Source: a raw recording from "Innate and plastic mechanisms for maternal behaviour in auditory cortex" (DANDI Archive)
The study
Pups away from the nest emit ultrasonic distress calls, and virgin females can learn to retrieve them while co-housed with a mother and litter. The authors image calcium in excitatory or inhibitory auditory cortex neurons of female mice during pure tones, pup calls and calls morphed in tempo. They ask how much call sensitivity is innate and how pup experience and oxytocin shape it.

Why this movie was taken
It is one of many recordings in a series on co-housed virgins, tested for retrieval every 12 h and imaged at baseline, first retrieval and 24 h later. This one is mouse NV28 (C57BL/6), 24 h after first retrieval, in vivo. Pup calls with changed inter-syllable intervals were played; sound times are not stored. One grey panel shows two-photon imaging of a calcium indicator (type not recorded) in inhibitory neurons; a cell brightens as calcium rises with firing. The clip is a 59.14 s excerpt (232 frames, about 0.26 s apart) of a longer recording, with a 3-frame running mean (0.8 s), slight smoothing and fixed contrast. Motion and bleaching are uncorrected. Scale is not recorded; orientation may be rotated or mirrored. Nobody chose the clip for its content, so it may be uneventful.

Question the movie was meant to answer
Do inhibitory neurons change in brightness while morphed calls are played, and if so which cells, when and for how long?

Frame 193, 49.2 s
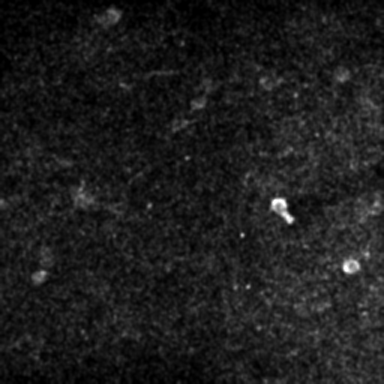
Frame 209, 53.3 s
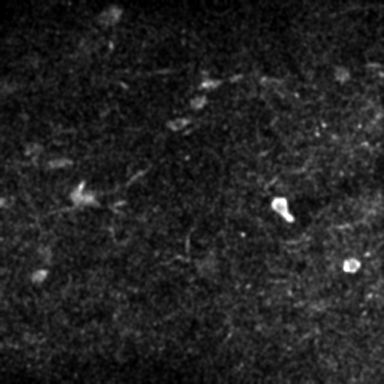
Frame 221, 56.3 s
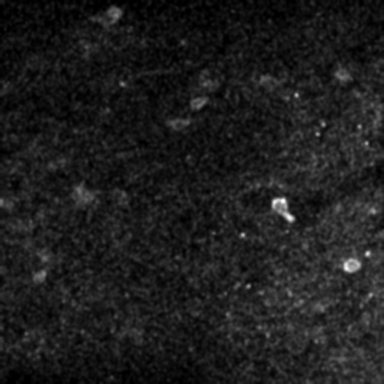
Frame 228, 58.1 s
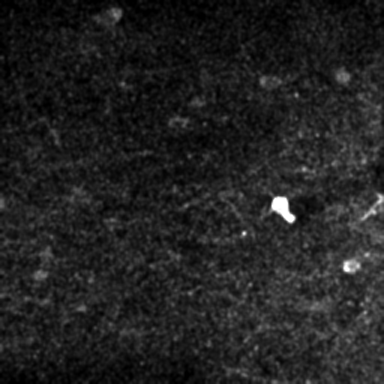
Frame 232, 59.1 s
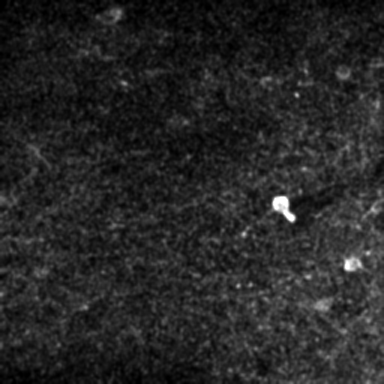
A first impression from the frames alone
The largest single-cell event begins before the neuropil pulse, and a separate border dendrite-like process lights with it. Seen: the tapered soma, neck and process rise from a low level at 56.3 s, are filled by 57.3 s and saturate from about 57.6 to 58.9 s. Most other somata stay quiet. A thick branched process at the field border, not prominent earlier, is brightest near 58.1 s, and the general neuropil rise becomes obvious only afterwards. Other work: same-class cortical interneurons are often coupled by gap junctions and can share inputs. Inference: two cells may share strong drive, or the process may belong to an out-of-plane partner. A strong interneuron burst ahead of a population pulse would differ from the usual picture, in which inhibition follows input. It is one event, and the tissue shifts near its end.

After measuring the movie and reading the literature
One bright neuron and a nearby branch flash
Near the end of the clip one inhibitory neuron has its largest brightening, a branch at the picture's edge joins it within about a quarter of a second and the background follows roughly half to one second later, but the branch joined only 1 of the neuron's 19 peaks, so no lasting link or leading role is shown.

What cannot be tested comes first: the border process cannot be traced to a cell without a z-stack, sound times are missing, and only one burst this large is in the excerpt. The repeat tests that could be run came out against a standing pair.

The event is real in the pixels. The tapered interneuron rises from about 1,500 to 2,632 raw units by frame 228, above its earlier maximum of 2,302. The soma clips, but an unsaturated ring rises too. A branched process at the right border reaches a contrast of 843, against 415 before.

The order the first reader saw also holds for this event. The taper clears noise at frame 223, the process at 224-225, background regions at 225-227, a lead of roughly 0.5-1.0 s over background. A slow creep of the field from frame 224 and the faintness of diffuse signal weaken it, and the 3-frame mean smears onsets by about one frame. The excerpt stops before the background peaks.

The interpretation does not follow. The process joined 1 of 19 taper peaks here and 0 of 9 small ones in the same-field tone movie, which has no comparable burst. Background-corrected correlation outside the event is near zero, although raw correlation is 0.25. Since 42% of frames lie near some fast taper rise, one match is unremarkable; that it fell on the largest peak is suggestive but chosen afterwards. Nor does the taper lead as a rule: in 11 earlier background pulses it was first in 3, level in 2 and later in 6.

Could processing have made it? Averaging cannot create a bright branch, but it can blur order. Clipping exaggerates the filled soma. Displacement is the serious artefact: a 1 px shift and dimming puncta coincide, faint segments lie there in frames 3, 72 and 107, and the closest shape match in the tone movie sits beside a focus excursion. Similar lateral shifts earlier, and the focus excursion itself, did not produce the bright branch, so I rate displacement at 15%.

The best reading is a strong burst of one active interneuron, with calcium in its own or another cell's neurite, as an ordinary field-wide rise begins. Ownership and cause are untested. The nearest paper opened, PMC6428725, reports soma and dendrites of hippocampal interneurons lighting together in vivo; what remains here is a single untraced instance in auditory cortex. Gap-junction coupling is known from slices (PMC5511827) but not evidenced here. The source paper could not be opened, and its record is silent on this.

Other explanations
1. Two interneurons with gap junctions or private shared input: about 8%. For: rises about one frame apart. Against: 1 of 19 and 0 of 9 peaks paired. Coupling that recruits only at the strongest burst is not excluded, because only one such burst exists.
2. Displacement brought the process into view: about 15% as main cause, minor contribution likely. For: about 1 px lateral shift at frames 224-226 and dimming puncta; the highest earlier contrast (415, 412) is at frames 3 and 2, and faint segments at the same place are visible in frames 3, 72 and 107; shape match to the event is highest in the tone movie (up to 0.59) in frames 135-153, next to a focus excursion. Against: the event's match is 0.86 and contrast twice any earlier value; shifts of at least 0.8 px in frames 1-20 give mean contrast 270 against 254; the focus excursion at tone frames 153-155 shows no such branch. Axial position was never measured directly.
3. The interneuron burst leads the population: about 5%. For: lead of about 2-4 frames in this event. Against: in 11 earlier background pulses the taper half-rise was more than one frame first in 3, within one frame in 2 and more than one frame later in 6. Pulse matching uses a loose window.
4. Clipping made the event: rejected, the unsaturated ring and process rise too.

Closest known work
Nearest, PMC6428725 (opened): two-photon calcium in CA1 interneuron dendrites in awake mice; large dendritic transients occur together with somatic ones and span the branch. Same: soma and neurite light together. Differs: hippocampus, dendrites traced to the soma. Left as new: only one untraced instance in auditory cortex.
PMC5511827 (opened): gap junctions raise firing of coupled cortical interneurons in slices. Same: mechanism invoked. Differs: no evidence of coupling here.
PMC7318612 (opened): axial motion changes intensity of structures small against the axial point spread. Same: the risk for thin neurites.
PMC4460767 (opened): firing and tuning of VIP and PV cells in mouse V1 and A1; no pairing or lead.
PMC8387235 (opened): same laboratory, photometry in auditory cortex of co-housed virgins; no such cellular events in the passages read.
PMC6245730, PMC7096537 (not opened, abstracts): interneuron activity before seizures, and propagation through coupled PV cells; leads only.

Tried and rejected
My first draft said the lead over background was within one frame; the onset test in a check went against that and it is withdrawn. My first lag estimate (unsaturated ring against background, r 0.66-0.71 at lag 0 to -1) is also withdrawn, because the ring contains neuropil. With the surround subtracted the correlation with the whole field is weak (0.11 at lag 0, best 0.26 with background two frames earlier), and subtraction itself biases it down.
Local-event screens missed the border process through area and edge limits, so their event rates are not used. Direct z in the border box was 9-11 at frames 226-229.
Raw border peaks in the tone movie (to 1224) rise with their surround; contrast stays at or below 369. The other NV28 movie, rec_15980832, shows a different field.

